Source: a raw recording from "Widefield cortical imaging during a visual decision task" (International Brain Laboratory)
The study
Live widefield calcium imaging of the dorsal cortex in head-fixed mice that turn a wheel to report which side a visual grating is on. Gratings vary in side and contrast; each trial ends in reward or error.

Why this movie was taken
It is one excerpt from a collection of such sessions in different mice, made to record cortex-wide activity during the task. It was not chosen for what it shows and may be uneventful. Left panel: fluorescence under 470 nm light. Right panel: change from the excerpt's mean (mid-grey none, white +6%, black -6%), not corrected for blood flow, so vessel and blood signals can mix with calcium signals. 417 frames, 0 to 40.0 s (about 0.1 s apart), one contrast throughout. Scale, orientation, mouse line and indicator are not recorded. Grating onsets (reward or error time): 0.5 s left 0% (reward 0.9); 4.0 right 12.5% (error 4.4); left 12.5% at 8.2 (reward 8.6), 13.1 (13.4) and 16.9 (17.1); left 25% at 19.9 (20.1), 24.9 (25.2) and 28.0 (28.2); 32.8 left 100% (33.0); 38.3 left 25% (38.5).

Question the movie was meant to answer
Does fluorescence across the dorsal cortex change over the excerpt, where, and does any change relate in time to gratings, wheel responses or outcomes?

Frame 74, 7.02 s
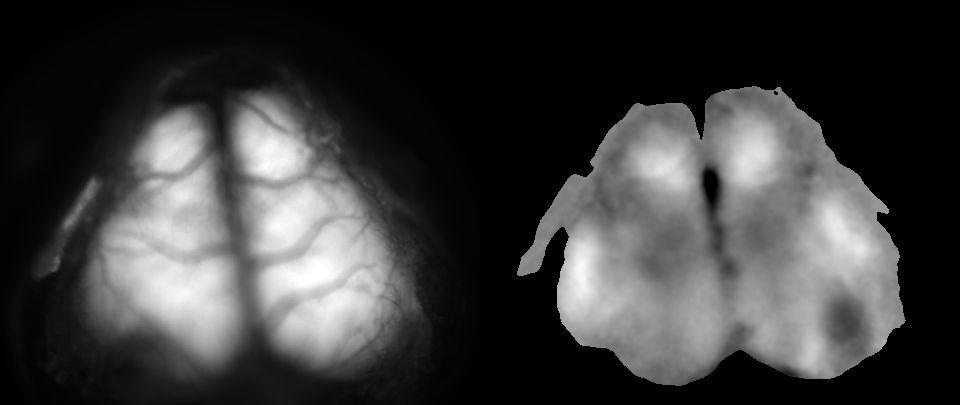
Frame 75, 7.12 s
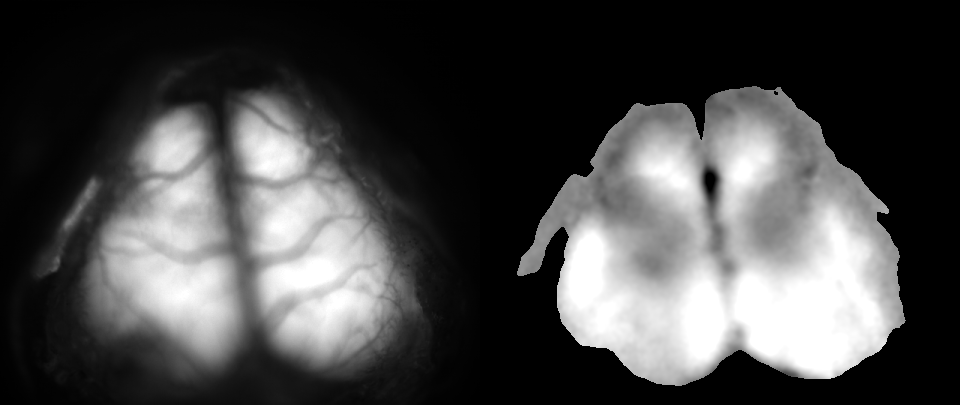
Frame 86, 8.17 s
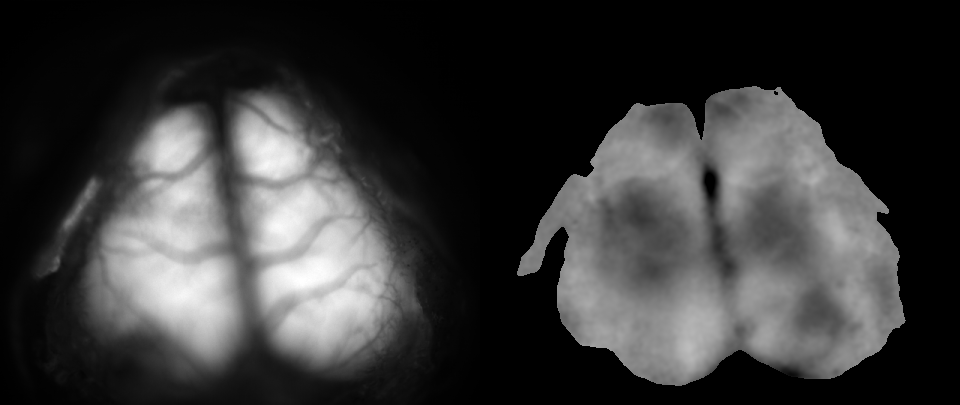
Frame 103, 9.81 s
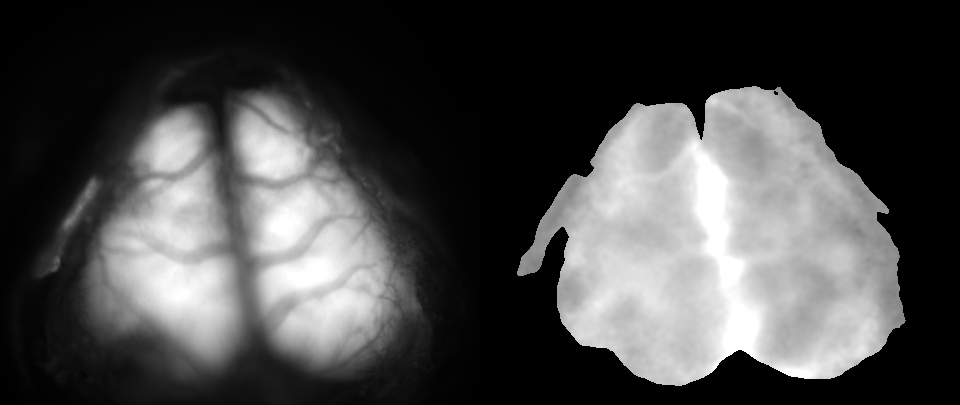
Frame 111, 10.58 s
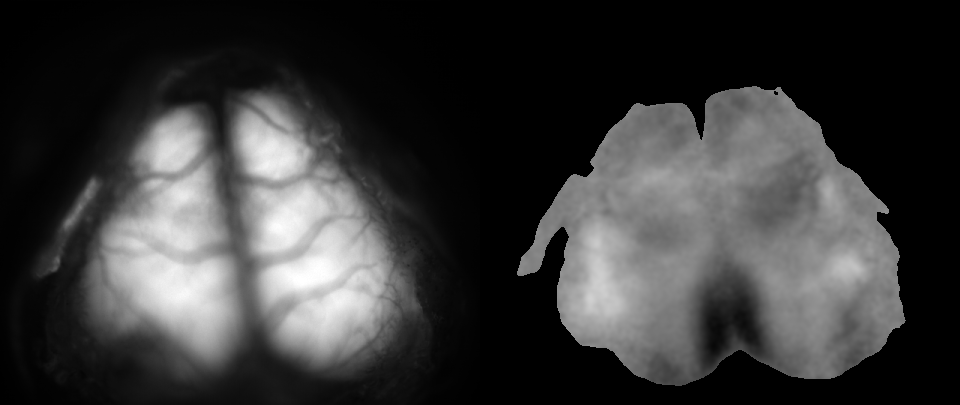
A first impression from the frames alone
Posterior cortex ignites on both sides within one frame, with no listed task event, then retreats in order. Seen: between 7.02 and 7.12 s posterior cortex goes from near or below its mean to beyond the +6% ceiling on both sides, while the anterior sinus stays dark. The activity then contracts posterolaterally and a small lateral focus is left at 7.98 s. The next grating is at 8.2 s. Established: blood flow is too slow for such a step, and spontaneous or arousal-linked events can engage visual and retrosplenial cortex together. Inference: this is a synchronous spontaneous burst, or a response to an unlisted visual change such as a screen event, blink or saccade. It is the largest posterior event seen and is not tied to the ten gratings.

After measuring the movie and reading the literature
Sudden two-sided burst in rear mouse cortex
Once in 40 seconds, about a second before a trial, the rear of a mouse's cortex lit up on both sides within a tenth of a second and faded over about a second; the signal is real, but without eye, face, screen or blood-correction records its trigger cannot be told.

The cause of this event cannot be tested here: eye, face, wheel, photodiode and 405 nm records are missing. The event itself is clear. Once in 40 s, at 7.12 s and about 1.1 s before a grating, the rear cortex brightened on both sides within one frame. Four posterior regions rose by 4.3 to 8.0%; in no other frame of this movie did all four exceed 1.65%. About 85% of posterior pixels rose by over 3%, against 31% in the next best frame.

It is one event in one of four mice. None of the other three movies has so fast and posterior a step: its one-frame posterior-minus-anterior rise is 4.4%, against at most 2.3% elsewhere. Size alone is not unusual. FD_21 rises as much over three frames (8.0% versus 6.2%), though from midline and somatomotor cortex and after an error.

Image processing is an unlikely source. Subtracting the excerpt mean cannot create a frame-to-frame step, and the rise is in the raw panel. Display clipping did exaggerate its extent in the right panel, and my smoothing of 2 px acts in space only. Frames about 0.1 s apart, with unknown averaging, hide any order within the rise. Shift never exceeded 0.06 px and bone rose 0.4%. Blood mixes into the later phase.

Several measurements qualify the first account. Left lateral cortex was rising before the step, and a focal dip had formed in right visual cortex. The sinus does not stay dark, but its 10% rise comes later and 16 other sinus rises are larger, so it is weak evidence for movement. The retreat is lateral on the right but backwards on the left, and a fixed map explains 87.5% of it. The dip is no reliable precursor: 1 of 9 dips there preceded such a burst.

Because the one error came 2.7 s earlier, I tested the end of the error timeout: 0 of 8 other errors show an equal step, one window truncated. The event map does not resemble the left-grating response.

I favour an internally triggered event, with or without an eye or body movement; this is inference. The nearest opened paper, PMC6510533, already describes bilateral ongoing activity exceeding visual responses. Saccades can drive V1 without patterned input (PMC9534749), and a screen event or epileptiform GCaMP activity (PMC5604087) is not excluded. What is left as new is one abrupt, posterior-selective example. No source paper accompanies the record.

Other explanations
1. Unlisted visual event, such as stimulus removal after the error (about 20%). The sole error is at 4.4 s, and the IBL task gives a 500 ms noise burst and 2 s timeout, so removal near 6.4 s is inferred. For: the focal dip starts near 6.4 s. Against: the burst is 0.7 s later; 0 of 8 other error trials match (one truncated); right visual cortex rose at most 1.9% within 0.6 s of the eight left gratings tested.
2. Epileptiform GCaMP event (about 8%). For: over 10% dF/F, abrupt, bilateral. Against: published events recur at 0.1-0.5 Hz, are stereotyped, are largest frontal-laterally and usually weak or absent in visual cortex (PMC5604087). At 1 in 40 s recurrence is barely testable, and the mouse line is not recorded.
3. Illumination, movement or splice artefact (about 4%). Against: regional map, bone +0.4%, no shift. Off-tissue light rose 1.2%, compatible with scatter.
4. Blood flow as the cause of the onset (about 3%). It probably contributes to the midline darkening and following trough.

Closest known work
Nearest: PMC6510533 (opened, passages). Widefield voltage and calcium imaging in a mouse visual task; bilateral ongoing fluctuations, strongest near the midline, exceed unilateral visual responses; monocular V1 is less bilateral. Same: bilateral, larger than grating responses, unrelated to gratings, with a lateral visual asymmetry. Left as new: only this single example's abruptness and posterior selectivity.
PMC9534749 (opened, passages): saccades drive V1 neurons even on a grey screen. Same: a route without a screen event. Differs: single neurons, no widefield map.
PMC5604087 (opened, passages): epileptiform GCaMP6 events; similar size and symmetry, different place and recurrence.
PMC5550430 (opened, passages): drug-induced interictal V1 events as standing waves, median 0.5 s; similar near-standing form, but induced and frequent.
PMC8385384 (opened, passages): flow method for spontaneous widefield bouts; no matching event in passages read.
PMC12894671 (not opened, abstract only): 5 Hz bouts shared by visual and retrosplenial cortex; same areas, oscillatory.

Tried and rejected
Shift, near-identical frames, saturation, global brightness: none explains the step. Retreat as a pure threshold effect: rejected on the right, less clear on the left. Error plus 2.7 s as a rule: 0 of 8 other errors. Expected stimulus removal about 0.9-2.0 s after reward: at most 1.7% in 8 main-movie rewards, but up to 3.1% in FD_28. Event template recurring in the main movie: next best projection 0.33 against 0.88. Size as the distinguishing feature: rejected, FD_21 equals it over three frames. Sinus jump as evidence for movement: largely withdrawn, 16 larger jumps elsewhere. Dip as a precursor: 1 of 9.

